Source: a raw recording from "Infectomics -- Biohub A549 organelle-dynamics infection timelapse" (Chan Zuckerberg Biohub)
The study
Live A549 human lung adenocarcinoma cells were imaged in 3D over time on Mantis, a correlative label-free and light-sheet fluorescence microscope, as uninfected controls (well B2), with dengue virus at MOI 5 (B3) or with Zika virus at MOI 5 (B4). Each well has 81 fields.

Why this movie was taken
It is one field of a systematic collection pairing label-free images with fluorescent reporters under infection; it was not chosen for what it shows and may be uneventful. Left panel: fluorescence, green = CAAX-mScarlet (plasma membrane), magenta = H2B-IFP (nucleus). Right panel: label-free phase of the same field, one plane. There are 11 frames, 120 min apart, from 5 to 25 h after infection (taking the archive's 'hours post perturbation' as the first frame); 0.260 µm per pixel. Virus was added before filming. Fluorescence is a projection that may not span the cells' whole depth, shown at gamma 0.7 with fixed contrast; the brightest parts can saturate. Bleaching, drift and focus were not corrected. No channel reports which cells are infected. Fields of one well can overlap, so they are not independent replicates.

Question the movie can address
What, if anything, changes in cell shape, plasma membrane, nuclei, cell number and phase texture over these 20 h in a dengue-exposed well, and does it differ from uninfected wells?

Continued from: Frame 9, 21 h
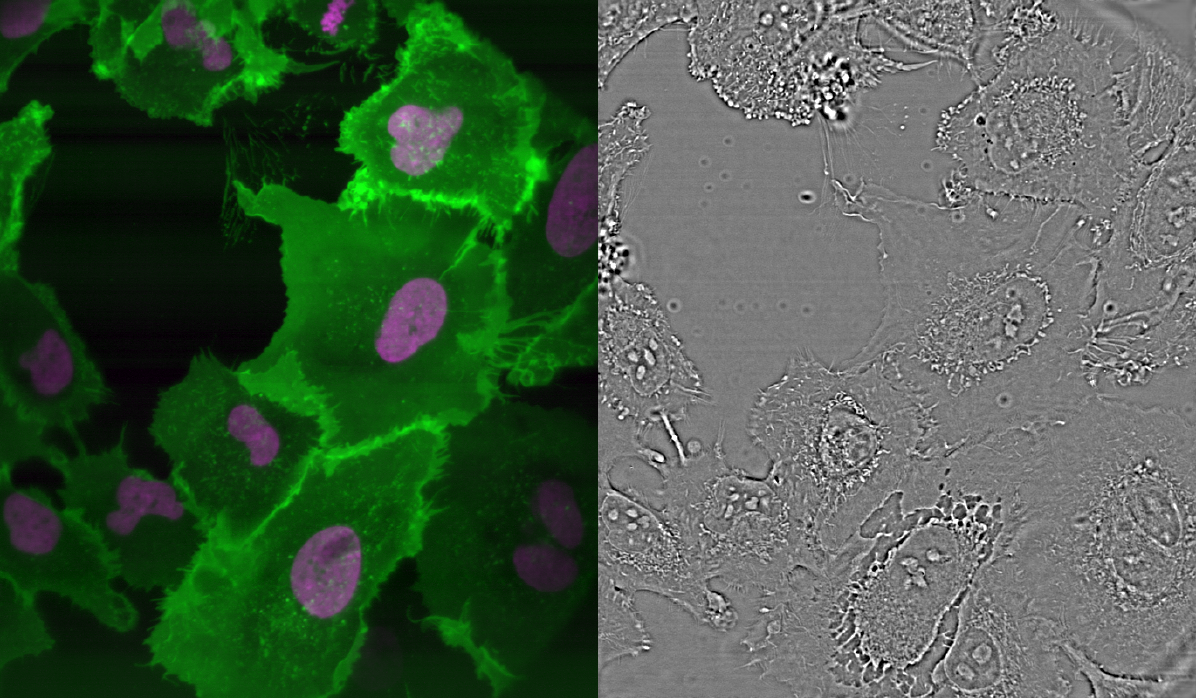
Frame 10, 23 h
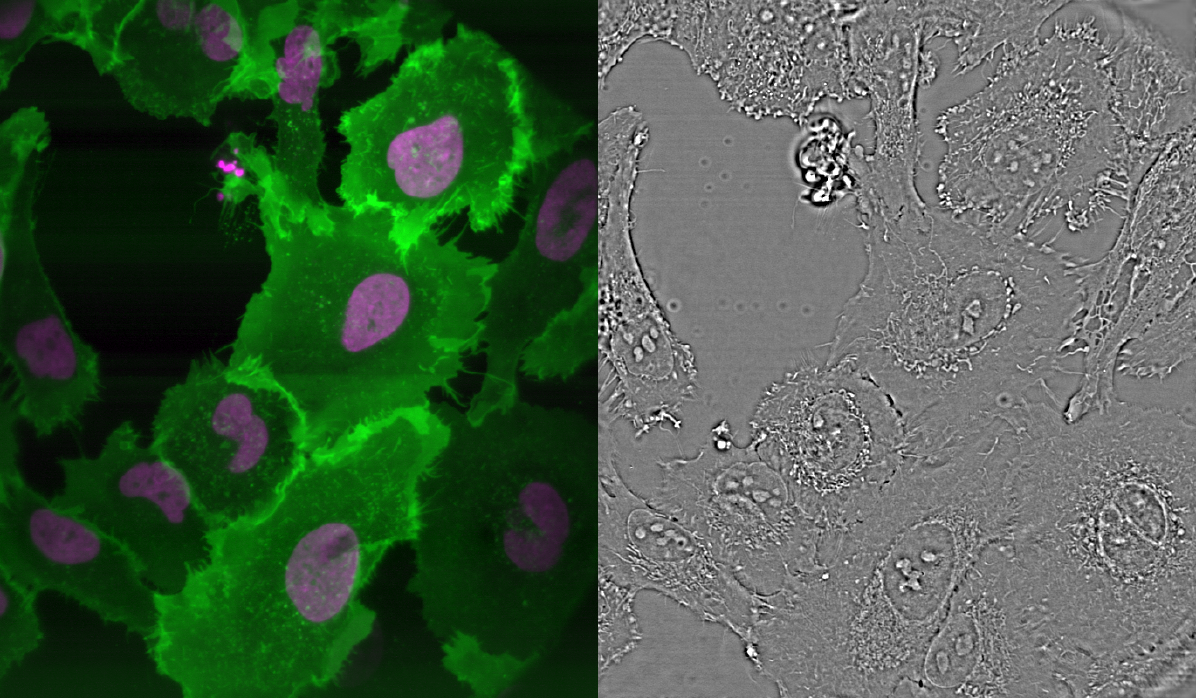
A cell has died, probably by apoptosis, on the ground the neighbouring upper cell occupied until 19 h. A refractile, blebbed body there carries several very bright H2B-IFP fragments, as expected of condensed, broken-up chromatin. It is most likely that cell, which had lost its nucleus from view and been replaced by a refractile clump by 21 h, so its death spans roughly 19 to 23 h. One death cannot be attributed to dengue.

A cell has stretched down from the top to meet the spreading cell. Its long nucleus has scalloped edges and a small knob; it lies near the compact nucleus seen at 21 h and could be a daughter nucleus re-formed after mitosis, but the second daughter would have to lie outside the field. The spreading cell's opposite margin is now jagged as its right-hand neighbour narrows to a tail. The central cell's nucleus has lost its deep lobes, again reversible.

The middle cell has compacted, with granular organelles filling the notch in its nucleus. The large lower-right cell is binucleate, as it has been since at least 15 h: its two nuclei, separated at 21 h, are pressed together again, so their joint outline looks curved. A small, dim H2B-IFP body beside them resembles a micronucleus. The ragged spaces around the lower cell's nucleus have vanished, arguing against progressive vacuolation.

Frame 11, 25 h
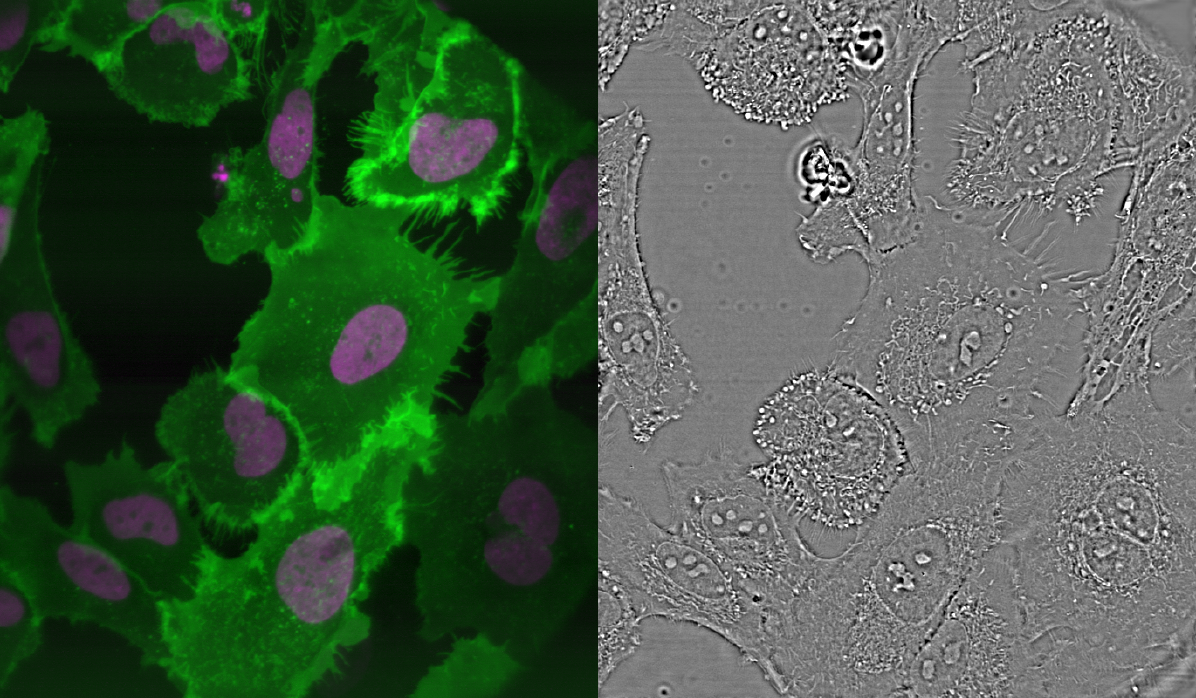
The spreading cell and the central cell are separating. The central cell has drawn its CAAX-dense margin back, and straight fibres now fringe both sides of the gap, mostly retraction fibres as adhesions give way. The central cell's nucleus has broadened and become notched again, another swing in its reversible deformation.

The cell that came down from the top has advanced past the apoptotic body and spread a lobe beside it. A small H2B-IFP body lies near its nucleus, which carried a knob at 23 h, so a micronucleus pinched from that knob is plausible; an engulfed apoptotic fragment is the alternative. The dead cell's chromatin is dimmer and less extensive, perhaps degrading or dispersing. A second refractile body at the upper group holds no visible H2B-IFP, although small bright H2B-IFP pieces lie at the field edge nearby; it could be another death or debris.

The middle cell has pulled away from its lower neighbours, and its cytoplasm and rim are now coarsely granular in phase, as in the upper cell beside the dead one. The lower-right cell's two nuclei remain pressed together with the small dim body in the notch between them. Through 25 h most cells remain spread and motile; nothing in this field alone separates a dengue effect from ordinary motility, division and occasional death.

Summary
These cells turn cortical tension, adhesion and membrane spreading into movement, and that accounts for most of this movie. At 5 h they were sparse and partly tethered. From 7 to 11 h the central cell flattened, moved upward and withdrew its rear, leaving retraction fibres at 11 h. Between 13 and 15 h a cell entering from the right spread a thin sheet that joined the two groups, while CAAX-dense ruffles and folds disappeared, probably drawn into spread surface. From 17 to 25 h contacts were repeatedly made and broken as the central cell alternately contracted and widened, its nucleus bending and recovering. The population also turned over. The upper-left cell probably divided between 7 and 9 h, after its chromatin became mottled and condensed, and the left cell probably divided between 19 and 21 h, leaving two smaller nuclei that together hold about its H2B-IFP signal. A compact nucleus at the top at 21 h may also have been mitotic. One cell of the upper pair probably began dying between 19 and 21 h; by 23 h a blebbed body with bright H2B-IFP fragments lay on its ground, indicating apoptosis. A second refractile body at 25 h may be another death. Identities across two-hour gaps are provisional.

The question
Shape and membrane change throughout, as expected of motile cells. Nuclei in view rise from 9 to 14, counting those cut by the border, through division as well as immigration. Uninfected fields show the same motility, retraction fibres and divisions, and also contain lobed, paired and micronucleus-like nuclei, so none of these marks infection. Phase texture differs late. From 17 to 25 h the very rough, refractile share of the image rose from about 1 to 3.5% here and from about 2 to 14% and 2.5 to 6% in two other dengue fields, but stayed below 2.5% in three uninfected fields. The excess comes from blebbed or refractile bodies and coarsely granular cells. No body with clearly fragmented chromatin was evident in the uninfected fields, although death was not counted systematically. This fits late injury from infection but does not prove it: there is one well per condition, fields may overlap, density and focus differ, the cut-off is arbitrary and no channel shows which cells are infected.

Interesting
Notched H2B-IFP lies inside a rounder phase outline in the middle cell (17–25 h), with granular organelles in the notch by 23 h. In other work flaviviruses, dengue included, gather ER into perinuclear replication compartments, forming rapidly from about 16 h with Zika (PMC10754076). Compression by such a mass is possible, but an uninfected binucleate cell shows a round vacuole in the notch between its nuclei, and the central cell's notches reverse. Staining for viral envelope protein, dsRNA, ER and lamin in both wells would test it.

Retreating cells leave fibres and puncta that persist for hours (7–13 h, 21 h). I am confident these are membrane remnants, less so that any are migrasomes, vesicles that grow on retraction fibres and stay adhered where they form (PMC5674152). TSPAN4 labelling and electron microscopy could identify them, and viral staining could show whether they carry virus.

Two cells may carry micronuclei. The binucleate lower-right cell keeps a dim H2B-IFP body beside its nuclei from 15 h on, and the cell from the top shows one at 25 h after a knob at 23 h, though there engulfed apoptotic chromatin is the alternative. Missegregation in mitosis could explain either; faster imaging, lamin staining and a phagosome marker would separate these.

